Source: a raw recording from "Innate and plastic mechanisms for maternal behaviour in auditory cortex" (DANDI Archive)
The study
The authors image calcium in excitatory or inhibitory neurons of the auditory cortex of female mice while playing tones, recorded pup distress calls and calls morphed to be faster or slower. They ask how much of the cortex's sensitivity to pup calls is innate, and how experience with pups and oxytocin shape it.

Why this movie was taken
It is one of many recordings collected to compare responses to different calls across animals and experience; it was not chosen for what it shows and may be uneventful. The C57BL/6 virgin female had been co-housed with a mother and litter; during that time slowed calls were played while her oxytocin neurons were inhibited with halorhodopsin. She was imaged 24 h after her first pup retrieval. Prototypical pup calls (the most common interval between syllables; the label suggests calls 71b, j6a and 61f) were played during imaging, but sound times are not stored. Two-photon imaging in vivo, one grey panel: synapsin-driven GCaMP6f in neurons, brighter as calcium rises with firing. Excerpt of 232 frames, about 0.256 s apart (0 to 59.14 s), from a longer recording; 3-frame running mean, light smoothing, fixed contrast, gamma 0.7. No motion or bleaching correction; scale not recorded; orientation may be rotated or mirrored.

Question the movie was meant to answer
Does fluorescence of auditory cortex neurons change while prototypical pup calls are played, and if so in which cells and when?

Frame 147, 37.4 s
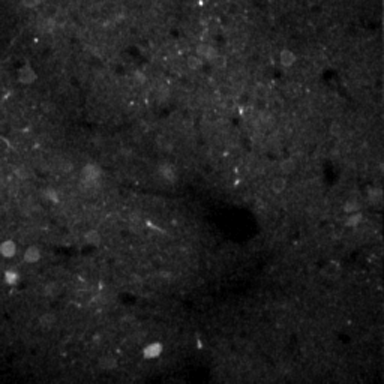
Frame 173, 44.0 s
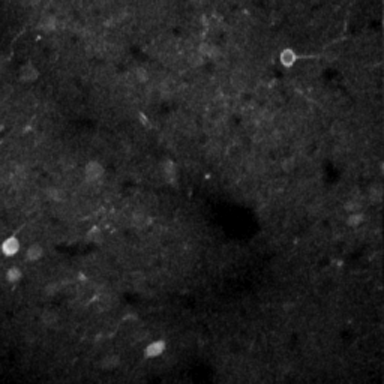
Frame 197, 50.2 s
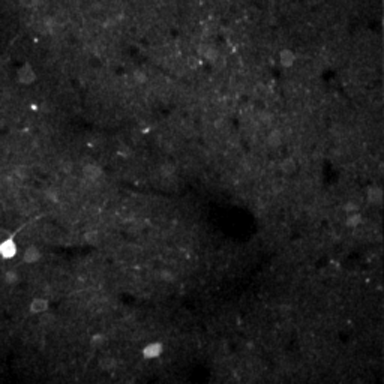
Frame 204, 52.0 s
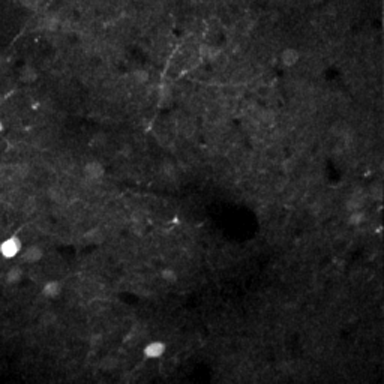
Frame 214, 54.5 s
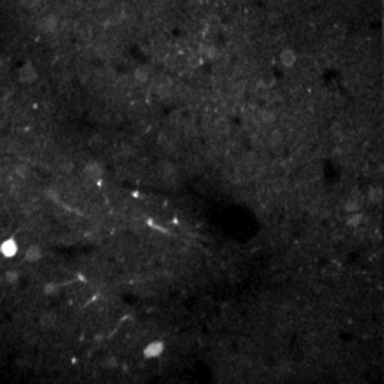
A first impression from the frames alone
One neuron escalates from silence through repeated bursts to about 9 s of near-saturated calcium while its neighbour stays quiet. The soma is dim for more than 30 s. It then peaks near 33.5, 42.2 and 47 s and saturates from 50.2 s, with a dip and recovery near 55.6 s. The peaks grow and the gaps shorten, from about 9 to 5 to 3 s. The dendrite rises and falls with the soma, while the inner cell, small vessel and background stay nearly constant, so a depth shift is a poor explanation. Each spike should decay faster than this, so the plateau implies continued firing or failing calcium clearance. Inference: call drive that accumulates across repeats, weakening local inhibition, intrinsic persistent firing, or early calcium overload. The quiet neighbour argues against a patch-wide change in excitability.

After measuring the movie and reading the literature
One quiet neuron starts firing in bursts
A neuron in a mouse's hearing cortex that was quiet for 32 seconds began showing calcium bursts and ended with one much larger, long-lasting rise whose flat top is display clipping; 2 of 25 bright cells in five other recordings do something similar.

The tests this claim most needs cannot be run: sound times are not stored, the excerpt ends before recovery, and there is no electrode record. The cause is therefore untested.

The activity itself is real, in one cell. The outer soma is flat for 32 s, then shows calcium rises peaking at 33.5, 42.5, 44.0 and 47.1 s and a much larger one from 49.4 s. The inner neuron, small vessel and neuropil do not follow it, soma shape is stable, and there is no positive relation to image displacement, so drift is a poor explanation.

Steady escalation does not hold. The first reader left out the 43.5 s event; gaps between main onsets are 9.0, 2.0, 2.8, 3.1, 2.1 and 3.3 s. With overlapping decay removed, the first four events measure 0.47, 0.47, 0.21 and 0.34, and a single jump to 1.36 follows. This holds across 12 analysis settings.

The flat top comes from the display ceiling; the long elevation does not. Clipped pixels fall from 172 to 51 by 58.9 s, and edge pixels show a decline with rises near 52.7 and 56.3 s. A synthetic flat plateau stayed flat in 6 of 6 controls. The fit's scale is poor, and on artificially clipped early events it did no better than the clipped trace. At 59 s the signal still exceeds every earlier peak. The decline is slower than the first event's 1.9-2.5 s decay: continued bursts are inferred, slower clearance is not fully excluded.

The three-frame mean blurs onsets and may merge events, and fixed contrast made the flat top. The excerpt decides what looks like an ending: a minute of silence then activity may be a slice of a longer irregular rhythm.

By a fixed rule, a silent start followed by 9 s above half maximum occurs in 2 of 25 bright cells in 2 of 5 other movies (both recover), and in 0 of 6 in this mouse's two other movies. Five of 25 have such long rises without the silent start. The pattern is uncommon but not unique.

The animal was stiller in the second half, and the compact neuron below follows displacement (r 0.59), though weakly within each half (0.18, 0.35). State may contribute, but this is unproven.

Nearest known is PMC6458908: single cortical neurons change firing over tens of seconds, largely with arousal. What is left is one more example, in auditory cortex. Irregular bursting of a bright cell is most likely.

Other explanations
1) Call drive accumulating across repeats. Needs sound times: cannot be run. Against: irregular onsets, no growth over the first 4 events. For: the fifth is largest. About 8%.
2) Local disinhibition. Needs inhibitory recording: cannot be run. The quiet inner cell is only one neighbour. About 4%.
3) Intrinsic persistent (barrage) firing. Needs cell type and electrophysiology: cannot be run. For: sustained late signal. Against: the first event decays normally, the late signal is modulated. About 5%.
4) Slowed or failing calcium clearance. For: late decline slower than the first decay. Against: decay after early events, falling clipped area, re-rises. Needs the frames after 59 s. About 6%.
5) Depth drift. Against: stable soma shape, inner cell and vessel; displacement correlation -0.17. No volume stack exists here. About 2%. Depth shifts do occur earlier (inner-cell dips at 12 and 21.5 s).
6) Behavioural state, as a contributor to the best explanation (about 20%, not exclusive). Mean displacement is 1.44 px before 26 s and 0.49 after, and the compact cell's deconvolved signal tracks displacement (r 0.59, circular-shift p <0.001). Against: its plain rises correlate only 0.18 and 0.35 within the two halves, focus shift could contribute, and the outer cell has no positive frame-level relation to motion. No pupil or running record.

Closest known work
Nearest: PMC6458908 (opened, passages). Single cortical neurons change firing over tens of seconds, largely with arousal, a substantial share anticorrelated with the population. Same: a slow active epoch in one cell that its neighbours do not share. Differs: frontal cortex, electrodes, hours of data. Left as new: only one more example, in auditory cortex, seen by calcium imaging.
PMC7459331 (opened, passages): sparse high-rate bursting neurons in mouse auditory cortex, partly with GCaMP6f. Differs: locked to a trained sound, about 150 ms firing windows, reliable over trials.
PMC3952511 (opened, passages): barrage firing induced in neocortical neurogliaform cells in vivo, about 36 s. Differs: anaesthetised, current-injected, hundreds of spikes to induce.
PMC8387235 (opened, passages): pup-call plasticity over days, not within a minute.
PMC9699699, PMC5904127, PMC5604087 (search text only): GCaMP toxicity or aberrant events; leads, untested.

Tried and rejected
Depth drift. Neuropil periodicity as a stand-in for call times: only a weak 21.8 s autocorrelation peak (0.36), similar to the spacing of the large motion epochs, not usable. Distant rim as a measure of saturated values: contaminated (correlation 0.70), replaced by edge-pixel fit and clipped-pixel count. First dendrite region missed the dendrite (0.02), replaced. An earlier draft counted 3 of 5 movies by eye; rec_15981240 (257,159) fails the fixed rule (longest 3.3 s above half maximum), so the count is now 2 of 5. Source paper text unavailable. A 3-frame mean (0.8 s) blurs onsets and can merge events; it cannot make 9 s rises.

